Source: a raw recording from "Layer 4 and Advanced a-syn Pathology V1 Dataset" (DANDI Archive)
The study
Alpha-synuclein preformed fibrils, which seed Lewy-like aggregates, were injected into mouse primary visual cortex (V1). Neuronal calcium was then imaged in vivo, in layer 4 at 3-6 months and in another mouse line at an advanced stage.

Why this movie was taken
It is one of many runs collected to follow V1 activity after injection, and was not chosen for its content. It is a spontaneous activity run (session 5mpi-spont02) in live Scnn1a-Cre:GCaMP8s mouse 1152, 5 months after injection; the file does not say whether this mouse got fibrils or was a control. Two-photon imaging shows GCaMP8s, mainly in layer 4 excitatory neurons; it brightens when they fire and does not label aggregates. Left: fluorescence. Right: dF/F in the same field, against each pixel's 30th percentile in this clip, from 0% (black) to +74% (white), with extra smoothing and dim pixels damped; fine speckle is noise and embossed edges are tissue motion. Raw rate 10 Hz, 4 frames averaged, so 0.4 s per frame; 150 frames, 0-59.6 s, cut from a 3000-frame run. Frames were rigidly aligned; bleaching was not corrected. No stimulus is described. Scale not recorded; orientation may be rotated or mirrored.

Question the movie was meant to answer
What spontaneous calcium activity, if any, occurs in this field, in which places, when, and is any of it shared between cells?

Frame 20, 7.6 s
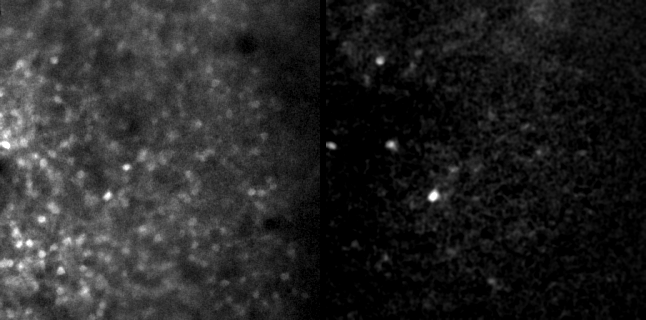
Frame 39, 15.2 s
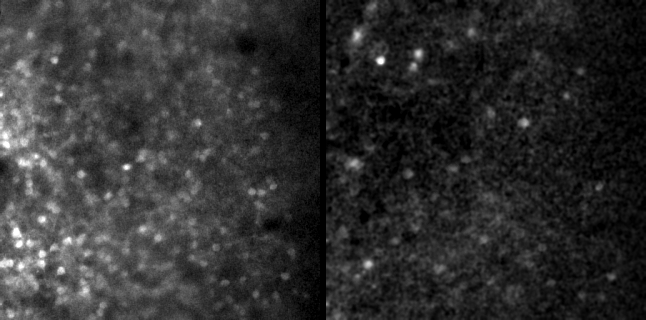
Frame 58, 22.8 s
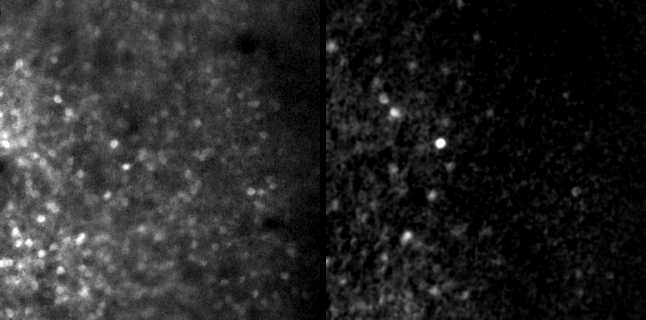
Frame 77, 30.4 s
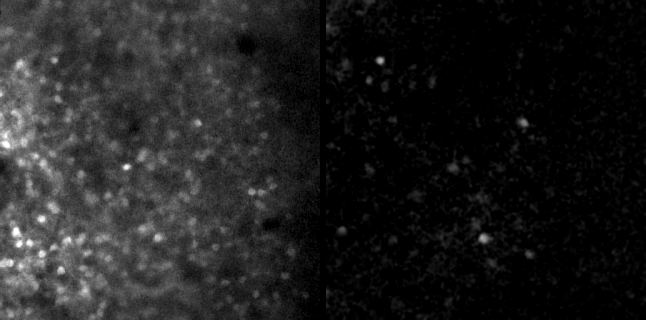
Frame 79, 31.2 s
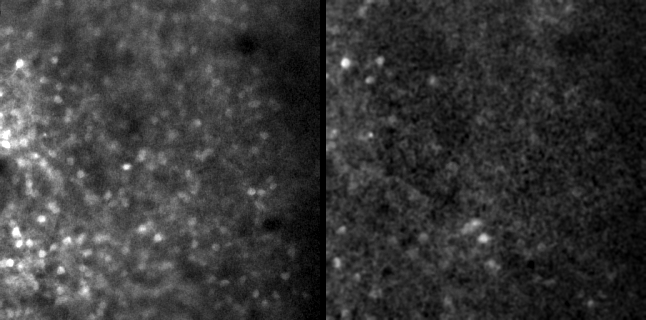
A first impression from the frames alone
The three-cell group may come on a third time, already at 2.4-4.0 s. Seen: modestly raised sites at 3.2 s match the neuron beside the compact cell and the upper close neighbour, with a faint blob near the lower one. All three are active at 22-24 s and again at 54-57 s. The notes count only the last two episodes. Inference: three joint episodes in a minute fit a recurring layer 4 ensemble better than coincidence, whether through shared thalamic input or recurrent excitation. Caveat: at 3.2 s many somata, including the compact cell, are modestly raised on a black background, so this first episode is the weakest.

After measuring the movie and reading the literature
Two V1 cells shared three brief rises
Two of three watched visual cortex cells brightened together in three of three episodes within a minute, the third clearly in only two, and it remains unsettled whether a wider cell group joined them, because that link weakened to chance once image movement was allowed for.

First, what could not be shown. The test that a wider group recurs with these cells came out against it once image movement was allowed for, the full run and behaviour were not available, and no other movie could be matched to this field.

What is seen: two of the three cells, the upper neighbour and the cell beside the compact cell, rise in three of three episodes. At 2.4-4.0 s they go from zero to about half above baseline, while the field is dimmer. The third cell is clear in two of three. The blob near it in the first episode is mostly another object five pixels below, bright from the first frame; the cell itself rises by 0.13-0.18 against about 0.5 later. It also starts at 19.2 s, before the cell beside the compact one, and a weaker joint rise at 47 s was overlooked. The compact cell takes no part.

Three joint episodes against a shift average of 0.85 gives P=0.065, for cells picked after viewing. Alone this does not beat coincidence.

Is there a wider group? Linkage to the trio outside the first episode predicts which other cells jump in it: rho 0.41-0.50, above all shifted seeds; 5 of the 12 best linked against 1 of 68 others. But after regressing displacement, structural match and trend, rho is 0.24-0.29 and 17-22 of 115 shifted seeds do as well. Movement may be the cause, or may accompany arousal that drives the cells; regression removes both. The two main cells keep the first and second largest jumps of 78.

Could processing have made it? Rigid alignment leaves sub-pixel displacement, but simulated shifts alter these cells by at most 0.08. Four-frame averaging (0.4 s) blurs onsets and can make sequential firing look joint, but would not create half-baseline rises. The dF/F panel's baseline and smoothing were avoided by measuring the fluorescence panel. Cutting a minute from a five-minute run leaves few events. A small depth change remains possible, though structural match is equally low at frames 1-4, when the cells are silent.

The general form, pair correlations that agree between clip halves, holds in five of five other movies, with movement not excluded. Recurring spontaneous ensembles are established in layer 2/3 of mouse visual cortex (PMC8376248), layer 4 co-activity in auditory cortex (PMC6737089) and locomotion effects in layer 4 of V1 (PMC5030095). The record reports none of this for these data, and no paper was found. Thalamic drive, recurrence and any fibril effect are untested. The result is ordinary.

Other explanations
1. Movement or focus producing or inflating the shared pattern: about 30% for the wider group, about 10% for A and C. For: trio mean follows displacement (r 0.63 detrended; hand-unwrapped trace); held-out link fails after regression; 5-95% spread of structural change in episodes about -0.15/+0.15, both signs, and decreases below -0.1 (15-23 of 242) are more frequent than in the controls (3-11), as are decreases below -0.2 (6-8 against 0-5). Against: half of 242 spots lie within about +/-0.04; only 5-8 rise >0.2; one quiet control window (frames 66-72) has a spread nearly as wide, -0.09 to +0.10; same match score with no signal at frames 1-4.
2. Chance overlap of independent cells (about 15-20% for the wider group): episode count P=0.065; one minute, slow decay, few events. Against: 87 triplets of 125,580 as tight as the trio, 0-2 in shifted data, though shared movement would also give this.
3. Arousal or running driving both displacement and firing: plausible, untested; no behaviour record. It is part of the neural reading, not separable from rival 1 by regression.
4. Field gain or neuropil (about 2%): field dim at 2.4-4 s, cell traces follow it by at most 0.05 for A, B, C.
5. A special local three-cell assembly (<5%): many triplets equally correlated (11 of 4,679 of similar span, trio included), B weak in episode 1 and early at 19.2 s.

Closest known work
Nearest: PMC8376248 (opened, passages): spontaneous and evoked ensembles in mouse visual cortex, awake, two-photon, tested with circular shifts; many recur over weeks; cells with positive and negative locomotion correlation. Same: recurring co-active cells. Differs: layer 2/3, no fibrils, longer, behaviour recorded. Left as new: only that it would be layer 4 of V1 in a fibril study, and group membership is not secured here.
PMC6737089 (opened, passages): layer 4 and 2/3 auditory cortex, ongoing activity with heavy-tailed pair correlations. Differs: area.
PMC5030095 (opened, passages): locomotion responses in layer 2/3 and layer 4 of V1, similar in both. Differs: no ensemble analysis in the passages read.
PMC8643497 (opened, passages): fibril-injected mice, layer 2/3 somatosensory cortex; pair correlations raised during whisking, not at rest. Differs: area, layer, injection site, group comparison.

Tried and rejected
- Movement/focus regression of the held-out test: came out against the wider group (rho 0.24-0.29; 17-22 of 115 shifted seeds at or above).
- Half-against-half stability after the same regression rose in 5 of 6 movies (for example 0.14 to 0.56). I do not use this rise: regressing the whole clip can itself put a shared pattern into both halves. Only the gain-removed values (0.14-0.55, null 95% at most 0.036) are quoted.
- Same field in the other 5-month session (rec_16238929): best match r 0.146 at (61,11), not convincing.
- First link test (rho 0.62; 9 of 12 against 3 of 77) used episode 1 in cell detection and baseline, and other windows gave rho -0.66 to 0.31; replaced by a check.
- Near pairs are no more correlated than far pairs (0.066 against 0.065).
- Population peak (0.315 against shift 0.283) is at 56-58 s; the 2-4 s episode is not a population peak.
- Not run: the full 3000-frame 10 Hz run, other sessions of the same cells, running or pupil records (not available).

